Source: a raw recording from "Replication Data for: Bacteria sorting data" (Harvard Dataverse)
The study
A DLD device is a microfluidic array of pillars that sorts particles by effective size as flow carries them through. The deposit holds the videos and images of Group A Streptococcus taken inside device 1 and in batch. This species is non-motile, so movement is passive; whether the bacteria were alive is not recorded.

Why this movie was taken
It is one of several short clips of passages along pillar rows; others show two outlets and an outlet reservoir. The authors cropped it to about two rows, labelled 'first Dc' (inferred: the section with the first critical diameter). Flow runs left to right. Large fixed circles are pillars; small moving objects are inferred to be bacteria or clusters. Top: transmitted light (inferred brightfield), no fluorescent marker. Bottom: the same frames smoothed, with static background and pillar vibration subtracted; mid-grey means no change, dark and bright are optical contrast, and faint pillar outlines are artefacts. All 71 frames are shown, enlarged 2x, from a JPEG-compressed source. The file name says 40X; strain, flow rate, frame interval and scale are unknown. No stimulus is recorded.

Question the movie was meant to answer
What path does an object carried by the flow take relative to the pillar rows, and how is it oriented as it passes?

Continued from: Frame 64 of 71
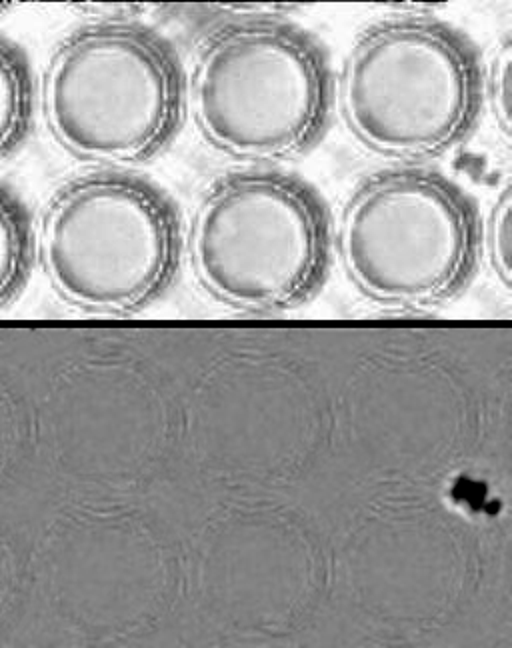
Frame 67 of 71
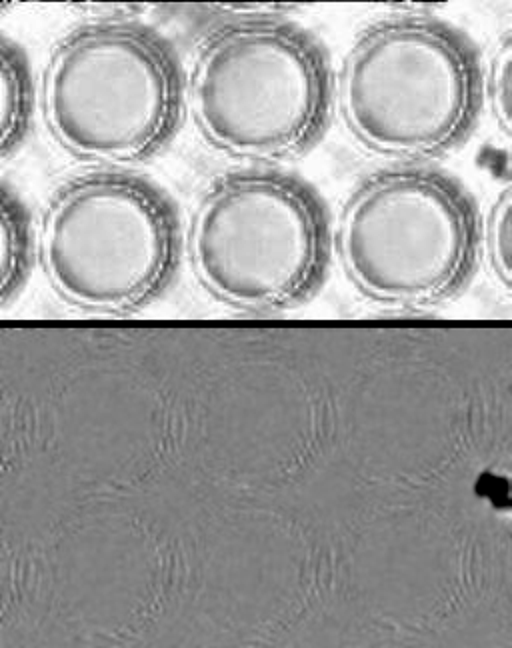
The flow is carrying the clump toward a fourth gap, and its cells edge toward the upper row again, the body by roughly a tenth of its downstream advance or slightly more. The small lobe had reached the upstream shoulder of the next lower pillar as this began, so converging streamlines or light contact could again be lifting the clump. The recurrence fits bumping along the tilted row, but the shift is small and the clump is starting to leave the field, so the sorting mode remains undecided.

Its pace levels off at the slow value typical of the open space, with no sign of adhesion. At frame 65 the long axis lies about 35° from the flow, back at its starting posture, and the lobe looks joined to the body's lower side, as it did in the previous open space. Both support a persistent connection between the cells. The lobe then starts to leave the field, so the clump's apparent shortening is not compaction, and its tilt can no longer be judged reliably.

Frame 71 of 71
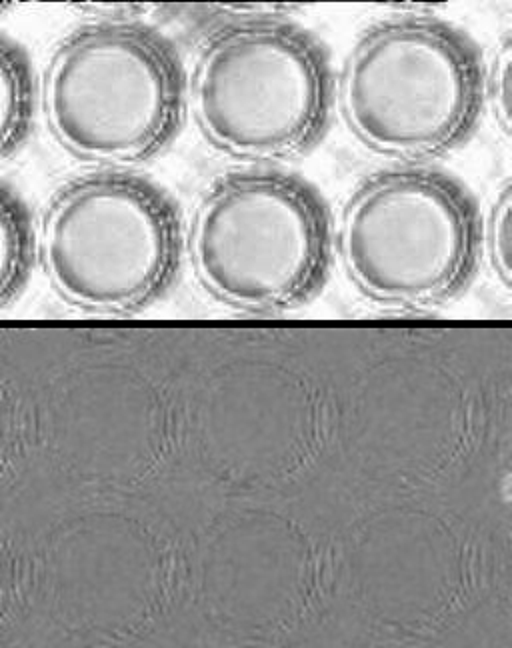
The flow carries the clump out of view toward the fourth gap. Its trailing edge speeds up as it goes, each step slightly longer than the last until only a bright optical fringe remains at frame 71, which repeats the acceleration at earlier entrances and argues against adhesion. The visible part of the body rises slightly at first, then hardly at all; with the leading part cut off, neither drift nor rotation can be measured securely. The shrinking outline is departure, not cells detaching.

No cells are visible in the lane behind it, so three constrictions have left no detectable fragments or clogging. Over this stretch the lobed clump was carried passively in one lane, fast in the gaps and slow between them, rising roughly with the tilted row with its small lobe leading on the lower side. It rocked by some 10° to 20° in each gap but did not tumble. A limited, recurring range of postures may therefore have set its effective size. The path fits bumping but cannot exclude a later zigzag, and whether this is a folded chain or an aggregate remains unresolved.

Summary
Group A Streptococcus cannot swim, so flow alone moves it through the pillars. In DLD generally, particles small enough to follow the streams zigzag between pillars, while larger ones are bumped along the tilted row, and for a non-spherical particle the critical size depends on its orientation in the gap (PMC7770818). Because cocci can stay joined after division, chain or clump shape and posture help set effective size.

At first only a very faint small object, perhaps a coccus or pair, crept past the third lower pillar (frames 1 to about 40). At about frame 13 a lobed clump arrived, probably several joined streptococci. It crossed the narrowest parts of three gaps around frames 25–28, 40–43 and 55–58, about 15 frames per pillar, without sticking or wedging. It ran roughly 40–50% faster in each gap than in the open spaces, as expected of a passive passenger. It rose toward the upper row at each entrance and eased back after each exit, keeping a small net rise about equal to that of the row. Its long axis swung toward the flow in each gap and back afterwards, without tumbling. It left by frame 71 with no visible fragments behind. Frame interval and cell viability are unknown.

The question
Partly. For this one clump, the path and posture are fairly clear. It stayed in one lane and passed each lower pillar at nearly the same distance (compare frames 26, 41 and 57), rising with the row's tilt of about 1°. In open spaces its long axis lay about 28–36° from the flow, small lobe leading on the lower-pillar side (frames 19, 34, 49, 64); in the gaps it aligned to about 15–22° (frames 25, 40, 56).

A constant distance from the row is what bumping predicts, and the authors labelled the clip 'displaced'. The frames alone do not prove it: converging and diverging streamlines could also give the lift and return, fringes hide contact, and three pillars with so gentle a tilt cannot exclude a later zigzag. One irregular clump also cannot show how single cocci or straight chains orient.

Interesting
1. The clump is lobed rather than a straight chain (frames 34, 49). It may be a folded chain or an aggregate; in other work, self-aggregation of streptococci has been attributed to M and M-like proteins (PMC6527014). I am fairly sure it is lobed, but unsure of the cause. Staining membranes and septa, and comparing M-protein mutants, would test this.

2. The cells stayed together through three constrictions, with similar lobe spacing each time (frames 19–64). Their junctions probably resist this shear, though the stress is unknown. I am fairly confident no large piece detached; a single lost coccus could be missed. Raising flow stepwise, with and without septum-cleaving enzymes or proteases, would show what holds them.

3. The clump rocked reversibly by about 10–20° at all three gaps (frames 20–34, 34–49, 49–64), body and lobe together, whereas compact objects in two other clips of this dataset kept turning in one direction past each pillar. Perhaps a clump nearly filling the gap is too confined to roll, so it presents a recurring effective width. I am fairly confident of the rocking, because fringe overlap should not tilt the whole outline, but unsure of the cause. Faster fluorescence imaging of labelled clumps, alongside rigid particles of matching shape and graded size, would test it.

